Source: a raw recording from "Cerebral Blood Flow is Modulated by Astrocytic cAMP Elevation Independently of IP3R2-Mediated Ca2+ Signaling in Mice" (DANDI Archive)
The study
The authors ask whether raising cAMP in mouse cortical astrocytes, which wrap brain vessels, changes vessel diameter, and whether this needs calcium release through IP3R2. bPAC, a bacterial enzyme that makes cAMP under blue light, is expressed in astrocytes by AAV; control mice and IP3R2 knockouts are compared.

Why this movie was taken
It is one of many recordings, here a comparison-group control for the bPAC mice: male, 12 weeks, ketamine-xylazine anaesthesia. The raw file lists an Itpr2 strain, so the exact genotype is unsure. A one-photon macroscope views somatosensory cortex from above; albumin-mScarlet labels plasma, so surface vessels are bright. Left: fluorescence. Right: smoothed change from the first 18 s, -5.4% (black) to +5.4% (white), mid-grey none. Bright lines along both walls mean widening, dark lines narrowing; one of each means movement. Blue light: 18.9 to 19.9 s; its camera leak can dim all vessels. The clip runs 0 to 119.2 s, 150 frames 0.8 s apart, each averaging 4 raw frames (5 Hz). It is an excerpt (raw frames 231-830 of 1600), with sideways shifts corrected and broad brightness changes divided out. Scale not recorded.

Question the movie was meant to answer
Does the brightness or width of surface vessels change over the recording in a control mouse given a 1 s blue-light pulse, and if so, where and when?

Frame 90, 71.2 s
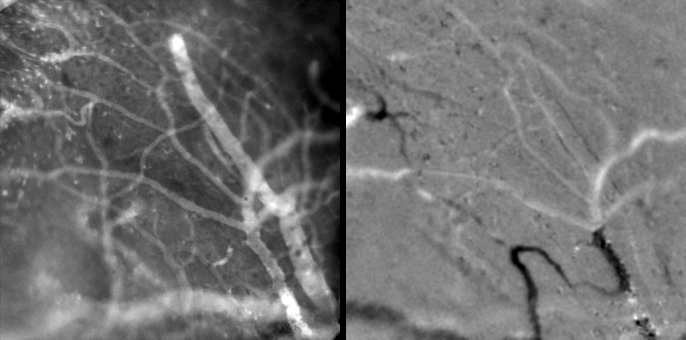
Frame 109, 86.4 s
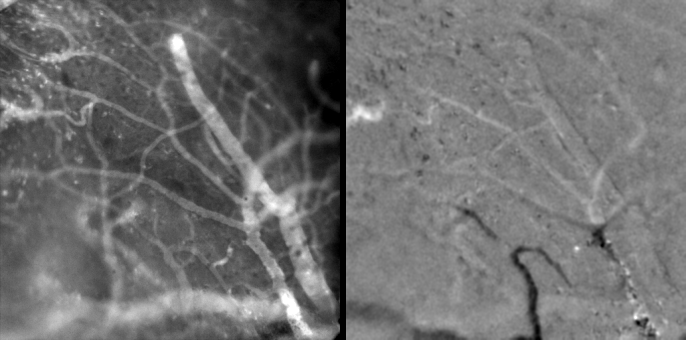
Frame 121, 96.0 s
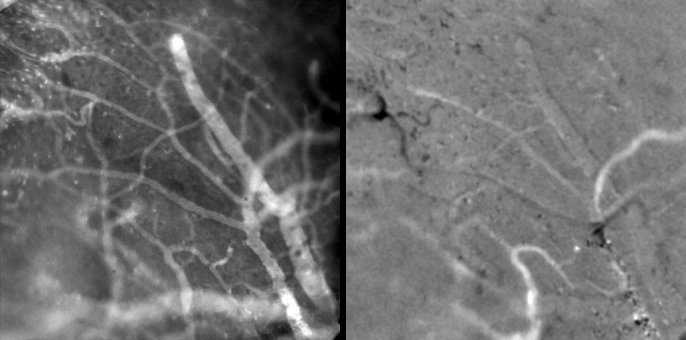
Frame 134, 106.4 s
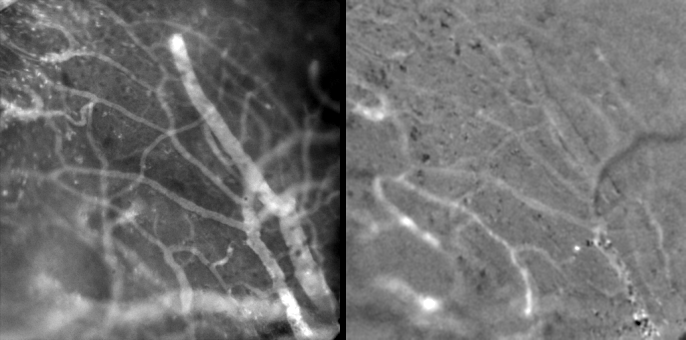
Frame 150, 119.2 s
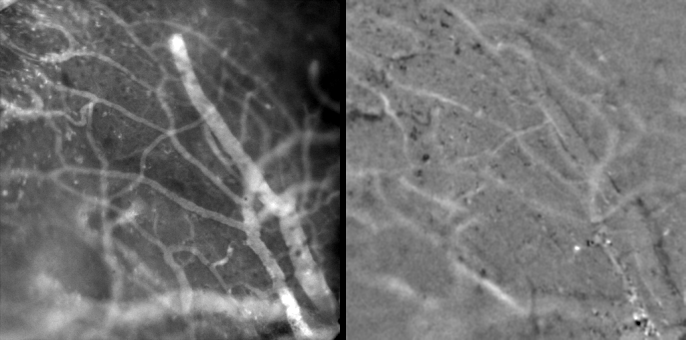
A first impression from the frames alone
Plasma appears to travel round a closed vascular loop and re-enter the stem it came from. Seen: plasma fills the stem (96.0 s), then the link to its vein end (98.4 to 101.6 s). A hairpin at the vein end and the side branch follow (104.8 to 106.4 s), then the straight branch (108.8 s), and the stem again (112.0 s). Established: steady flow cannot run the same way round every part of a passive loop, because the pressure drops must sum to zero. Inference: either another inlet at the hairpin supplies the side branch (the upstream stretch or the edge tributary), or pressures vary enough for the parts to take turns, or two of the vessels cross at different depths. The notes raised the loop only to set it aside; each option would be informative about venous anastomoses.

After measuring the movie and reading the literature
Apparent plasma loop is one tributary draining two ways
In one recording of a mouse's brain surface, plasma that seemed to circle a closed ring of vessels instead came in from a small side vessel at the image edge and spread both ways, up to the vein and down towards the stem, so there was no sign of it going round the ring.

Two tests that could decide this fully, raw 5 Hz traces and a depth stack, cannot be run here. One measurement also goes against my reading: a short vein segment brightens before the hairpin's vein end in 5 of 5 gradable events.

The first reader saw plasma fill a stem, a link up to a surface vein, a hairpin beside the link's vein end, then a side branch running back to the stem. That looks like a closed circuit, which steady passive flow cannot sustain. The reader listed another inlet at the hairpin as one way out.

The order of brightening is real. A front runs down the side branch from frame 131 to 138, while off-vessel patches stay flat. Stem and link carry plasma towards the vein at the same time.

The step that would close the circuit fails. For circulation, plasma must go down the hairpin. Measured, the hairpin carries the signal of a small edge tributary up towards the vein: 7 of 7 gradable events out of 10, of which 5 of 5 in the window in question. Lag behind the tributary grows from 0.08 to 0.60 frame along the hairpin, in the unsmoothed panel too, and after removing the neighbouring vein's signal. At onset the tributary and hairpin foot brighten one frame before the hairpin's vein end. Simulated averaging of four raw frames with no true delay gives at most about 0.16 frame.

The vein segment's lead does not grow going down the hairpin late in the movie, as downward travel would need; early it does over the top 16 px, with weak correlation. At frame 32 the tributary lags, and in frames 61-118 the hairpin lag is small.

The simplest network is a tributary that splits: one arm drains up the hairpin into the vein, the other down the side branch to the stem's foot, and stem and link lead to the same vein about 25 px further along. Everything can run downhill in pressure. That the side branch joins the stem is weakly supported (p 0.043). Pressures, vessel type and the cause of the plasma patches are untested.

Three other movies, viewed only, showed no comparable loop. The source paper's text was not reachable. The nearest opened paper concerns capillary bifurcations. What remains is one tributary in one field of one mouse: ordinary plumbing, low interest.

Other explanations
(1) Plasma from the link goes back along the vein and down the hairpin (the reader's order; needs varying pressures). For: link fills first; vein segment leads the hairpin in 5 of 5 gradable events. Against: hairpin direction 7 of 7, tributary onset first, link-end R2 0.11, no downward lag gradient late. About 4%.
(2) Upstream vein feeds the hairpin, no circulation. For: hairpin enters upstream of the link, so pressure rules are obeyed. Against: at frame 134 the upstream vein is -1.7 while the hairpin's vein end is +2.1, and the direction is wrong. About 4%.
(3) Overlap in depth. At the hairpin junction: against it, TR and hairpin foot share r 0.97. At the stem foot: against it, only p 0.043. About 15% for either; overlap would also mean no circulation.
(4) Projection, averaging or excerpting. 4-frame averaging: simulated, zero true delay gives -0.16 to +0.14 frame and signs are recovered for delays of 0.25 frame or more, so +0.4 is not expected from averaging; a brief reversal shorter than 0.8 s could still be hidden. En-face projection could fake a junction (rival 3). The excerpt cuts off later events but does not create the order. Smoothing: left panel agrees. About 2%.

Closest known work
Nearest opened: PMC6750893 (passages), red-cell flow at divergent and convergent capillary bifurcations in mouse cortex. Same: blood dividing at diverging junctions in mouse cortex. Differs: capillaries, no surface vessel loop, no plasma patches.
PMC4332216 (opened passages): the mouse pial venous system starts as a dense plexus at birth and most surface veins are pruned. Same: interconnected surface veins. Differs: neonates; no loop tracing in the passages read.
PMC7571285 and PMC6941945 (abstracts only): uneven red-cell partitioning in artificial networks.
PMC4605724 (abstract only): laser speckle in rat muscle venules.
Left as new: nothing general. Only that one tributary in one field appears to drain both ways; no paper found traces this, but the search was limited.

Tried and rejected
Checked: repeated frames; off-vessel drift; smoothing, via the left panel, and four detrending widths; leaving out the first bolus, lag +0.35; spill from the vein; 4-frame averaging by simulation. Positive control: the side branch, whose direction is visible by eye, gives +1.0 frame over its first part, and is positive in all 10 tributary events. Side result, not the subject: the link's lag is negative in frames 29-100 and positive in 1-28 and 101-150, so the link itself may reverse; weakest windows r 0.24-0.48.

